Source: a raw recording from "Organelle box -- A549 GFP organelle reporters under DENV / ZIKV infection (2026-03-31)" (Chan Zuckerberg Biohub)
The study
Live A549 human lung adenocarcinoma cells, each well carrying one GFP-tagged organelle marker, were imaged in 3D every 6 hours under four conditions: two uninfected replicate wells, a Dengue-virus-infected well and a Zika-virus-infected well. The collection pairs organelle markers with label-free images over time.

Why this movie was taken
It is one of 18 uninfected control fields for this marker (wells A1 and B1), from well B1, for comparison with infected fields; it was not chosen for what it shows. Left panel: GFP-tagged SEC61B, marking the endoplasmic reticulum, as a maximum projection that may not span the whole cell depth. It is shown at reduced size with gamma 0.7 and fixed contrast; the brightest parts can saturate. Right panel: label-free phase of the same field, one plane, reconstructed from brightfield. Spinning-disk confocal, 0.352 µm per pixel. Only 4 frames, at 0, 6, 12 and 18 h after the first, so cells can move, divide or detach unseen between them. No correction for bleaching, drift or focus was added. Virtual-stain predictions of nucleus and membrane are not shown. Fields of one well may overlap and are not independent replicates.

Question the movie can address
Without virus, what do the cells and their SEC61B signal look like over 18 h, and what, if anything, changes?

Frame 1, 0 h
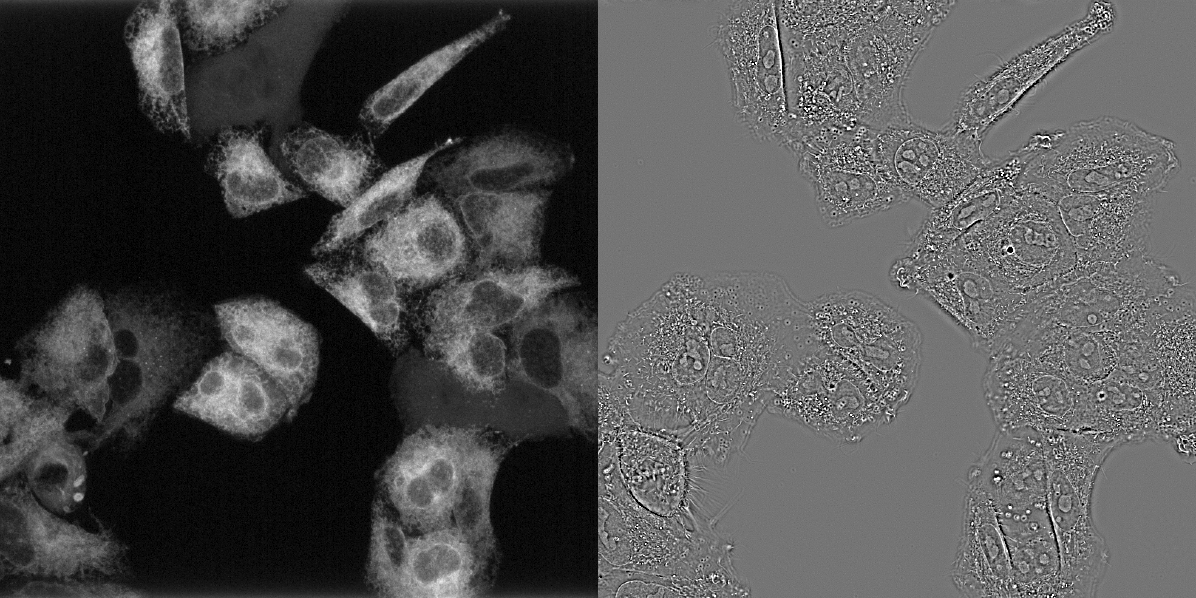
These A549 lung adenocarcinoma cells grow as a patchy epithelial sheet covering about 60% of the field, and their endoplasmic reticulum (ER) is reported by SEC61B, the tail-anchored beta subunit of the Sec61 channel through which new secretory and membrane proteins enter the ER. The ER is one continuous membrane system, running from the nuclear envelope through dense perinuclear membrane to thinner peripheral tubules. Flaviviruses such as Zika depend on Sec61 and remodel ER membrane for replication [PMC6971992], so this uninfected well shows how much the ER varies without virus.

At the start, most cells have an ordinary interphase ER: SEC61B rims the nuclei, is dense around them and frays into a lacy network at many cell edges. Phase shows nucleoli within intact nuclei, granular cytoplasm and, at lower right, scattered refractile droplets. One elongated cell extends away from its neighbours. Both bright cells of the central pair appear to contain two nuclei or lobes, perhaps from failed cytokinesis. Marker level differs widely: a few flat cells are faint and almost featureless, with signal nearly as strong over the nucleus as around it, so it may not be ER membrane. One domed cell at lower left is probably in mitosis: an irregular SEC61B-free centre, with no nuclear outline or clear nucleoli in phase, is wrapped by curved ER, and retraction-like fibres fan out beside it. It also holds a few bright SEC61B clumps, so clumped signal alone cannot indicate infection.

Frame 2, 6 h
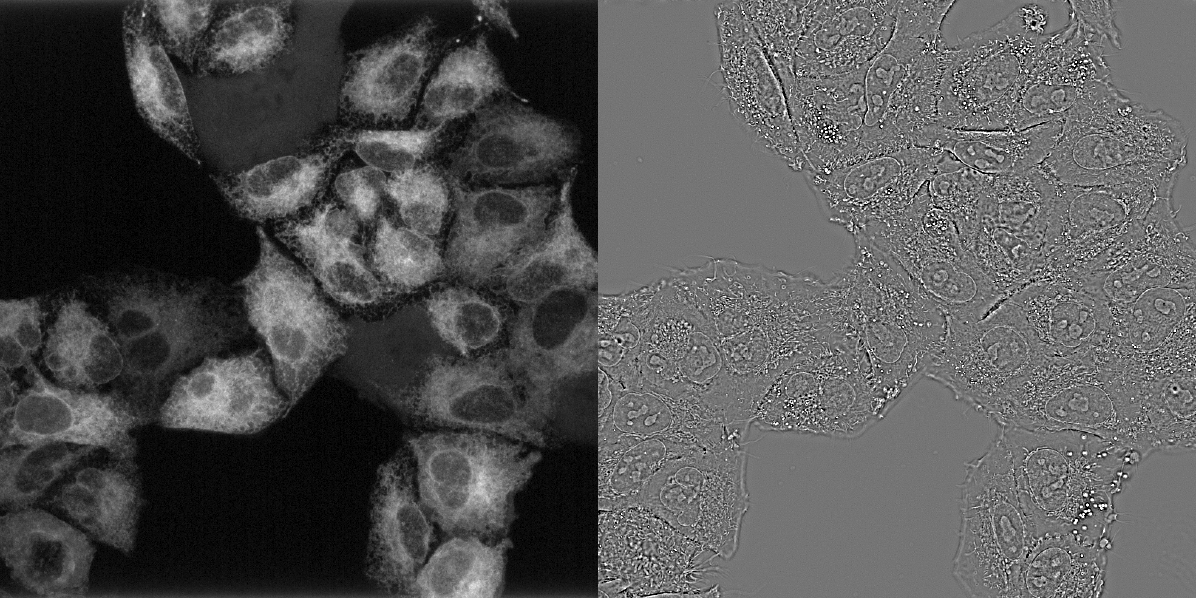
The uninfected cells have spread and crowded together, joining separate islands into a more continuous sheet that now covers about 71% of the field. The central pair has spread too, and its upper cell has probably stretched to bridge the gap to the larger group; the upper gap has filled as well. The elongated cell is no longer recognisable; it may have shortened, divided or moved. Where one large bright cell dominated the central group, several smaller cells with compact nuclei now pack together, through division, migration or both.

Most cells keep their interphase ER through this rearrangement: SEC61B still rims nuclei, concentrates beside them and forms open lace in thin margins, as expected if tubules extend into spreading cytoplasm. Faint, flat cells remain faint, supporting stable differences. The lower cell of the central pair still appears binucleate, but the bridging cell now shows one notched nucleus, so lobing may explain some apparent pairs. A compact cell in the lower-left corner again has an irregular, rimless SEC61B-free centre wrapped by curved ER, with no nuclear outline in phase and fibres at its edge. It is probably in early mitosis, when a zone around the spindle is kept free of ER [PMC10336565]; whether it is the domed cell from 0 h is unclear. Refractile droplets are now gathered along one lower-right cell's edge, perhaps lipid droplets or shed vesicles, so these too occur without virus.

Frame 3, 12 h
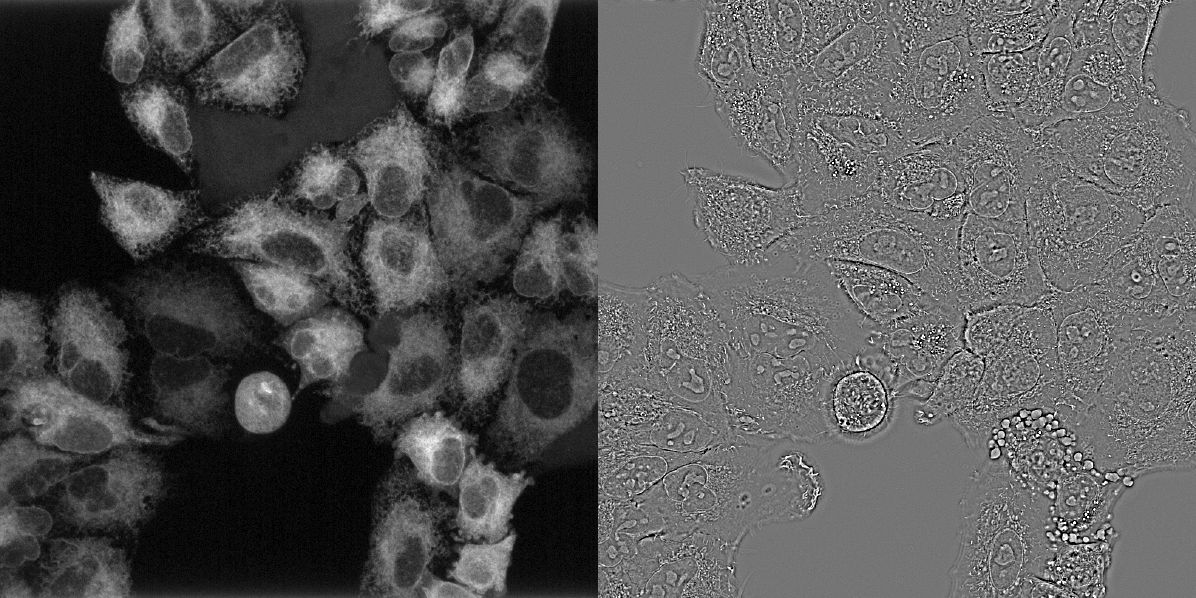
The uninfected sheet keeps remodelling and covers about 81% of the field. The bright central pair is gone in its spread form; nearby lie two compact cells, each with two nuclei or lobes, and one fully rounded cell, all of similar SEC61B brightness. Each compact cell covers less than half the area of either pair cell at 6 h, so one of the pair may have divided while the other rounded, though contraction or incoming cells would fit too. The rounded cell, about 20 µm across, is probably in mitosis: fine retraction fibres radiate from it, and SEC61B fills its body except for an oblong dim zone flanked by bright patches, as expected if chromosomes and spindle keep ER out. No DNA marker confirms this, so detachment or dying remains possible. The faint neighbour with two nuclei now looks like two abutting cells, each spreading its own cytoplasm away from the shared border.

At lower right, refractile spheres 2–3 µm wide now line the margins of contracted cells with dense, bright SEC61B. Some lie just outside the ER and others overlap dim SEC61B, so surface blebs or shed vesicles now seem likelier than lipid droplets, reflecting perhaps local stress or re-spreading after division. One nearly uniform faint cell has contracted into compact lobes beside an ER-rich neighbour. Elsewhere, a ruffled lamella at lower left extends with little SEC61B, suggesting that its membrane advances ahead of the ER. Rounding and apparent blebbing therefore also occur without virus.

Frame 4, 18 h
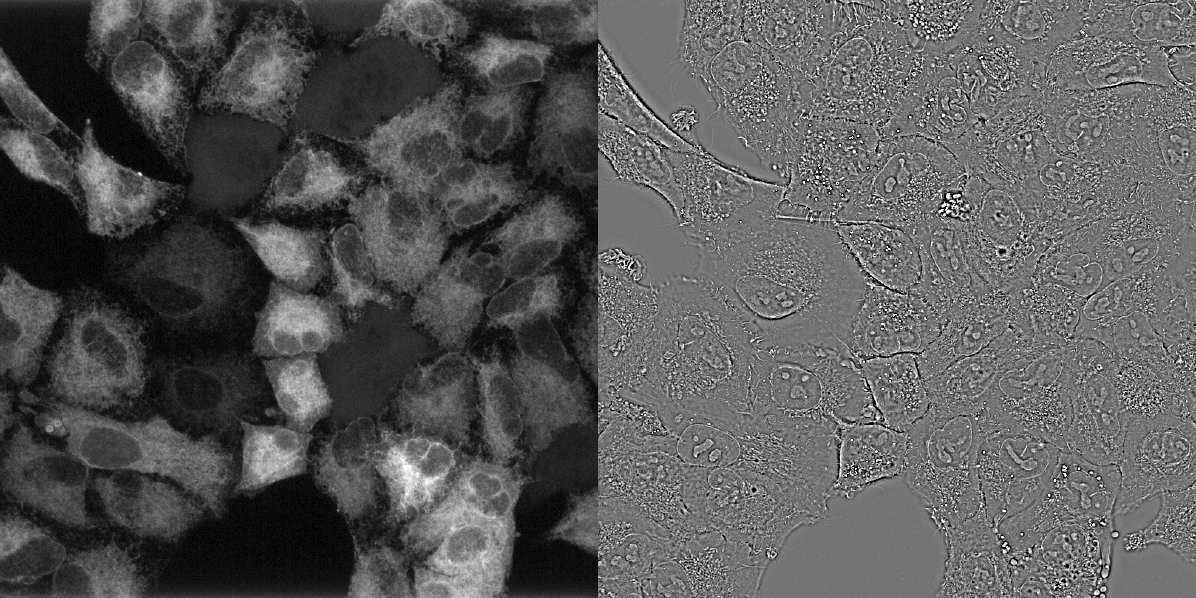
The uninfected sheet keeps closing, now covering about 92% of the field, while slender cells enter along the remaining upper-left gap. Two compact, SEC61B-bright cells lie beside the place of the single rounded cell, below two other compact cells, making four of similar size and brightness. This favours mitosis at 12 h over death, with the daughters re-spreading and rebuilding an interphase ER, although division itself was missed and migration could also have brought cells in. The two faint cells that abutted at 12 h are now well separated, each with one rimmed nucleus, so the earlier "binucleate" cell was probably two adjoining cells or a recently divided pair.

At lower right, the refractile spheres are much fewer and the cells have spread, with lacy ER around lobed or multiple nuclei. If these are the same cells, whatever caused the blebs was largely reversible. The central uniform faint cell that had contracted is broad again, to about 1,000 µm², while the upper faint area has come apart into two separate cells. Their signal still spreads almost evenly over nucleus and cytoplasm, unlike dim cells with an ER rim, and its level has hardly changed since 0 h. That suggests a soluble source, such as free GFP, more than ER-bound SEC61B, though autofluorescence is possible. Across 18 h, cell shape, neighbours and crowding change far more than the interphase ER's basic layout.

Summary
A549 cells build one continuous ER from nuclear envelope to peripheral tubules, and SEC61B marks this membrane, where new secretory and membrane proteins enter. At 0 h the cells form separate islands, with SEC61B rimming nuclei, dense beside them and lacy at thin margins. The islands join by 6 h, and the sheet grows from about 60% to 92% of the field by 18 h. Spreading, migration and probably division all contribute, but 6 h intervals hide most of the steps.

Probable mitotic cells appear at 0 h and 6 h at lower left, where ER wraps an irregular, rimless ER-free centre, and at 12 h, when a rounded cell has a dim zone within its SEC61B. Two compact, bright cells lie beside its place at 18 h, which favours mitosis without proving it. At lower right, scattered droplets (0 h) and droplets at one cell edge (6 h) precede many refractile spheres along contracted cells (12 h). Spheres are much fewer at 18 h, when cells there are spread, so their cause was probably reversible. Throughout, spread cells keep an interphase ER while their shapes and neighbours change.

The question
The movie answers this partly. All four frames show that, without virus, most cells keep a perinuclear-dense, peripherally lacy SEC61B pattern, with strong differences in brightness between cells. What changes is crowding, cell shape and neighbour contacts (0 to 18 h), plus local events: probable mitoses with ER cleared from the cell centre, clumped SEC61B at 0 h, and rounding and refractile spheres at 12 h. These features alone therefore cannot identify infection. In one dengue and one Zika field viewed for comparison, compact, very bright SEC61B bodies beside nuclei are common by 12 to 18 h, as reported for flavivirus-concentrated ER [PMC10754076]; they are scarce here. Six-hour gaps prevent secure tracking and leave division unproven. Projection, gamma and possible saturation limit claims about ER amount or fine structure. The faint cells' nearly steady level argues against strong bleaching, but focus could still alter brightness. One field cannot give event rates or a statistical comparison with infection.

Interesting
1. Some faint cells have nearly uniform signal, even over the nucleus, and occur in every frame. A soluble source such as free GFP fits best; autofluorescence after loss of the tag remains possible. I am confident of the pattern, not the cause. Unlabelled parental cells, anti-SEC61B staining and a GFP blot would help.

2. The refractile spheres at 12 h line the margins of SEC61B-rich cells, some overlapping dim ER, and are much fewer by 18 h. This suggests blebs or shed vesicles in cells that recover, from stress or from a recent division, with moderate confidence; lipid droplets or replacement by neighbours remain possible. Imaging every few minutes with membrane, neutral-lipid and death dyes would distinguish these.

3. Several bright cells contain two or apparently lobed nuclei, each rimmed by SEC61B, including the lower cell of the central pair at 0 and 6 h and lower-right cells at 18 h. Failed cytokinesis or nuclear mis-segregation could cause this. Confidence is moderate, because overlapping cells and notched single nuclei can mimic it: one faint "binucleate" cell later resolved into two cells. DNA and membrane dyes in full 3D, with frequent imaging through mitosis, would test it.

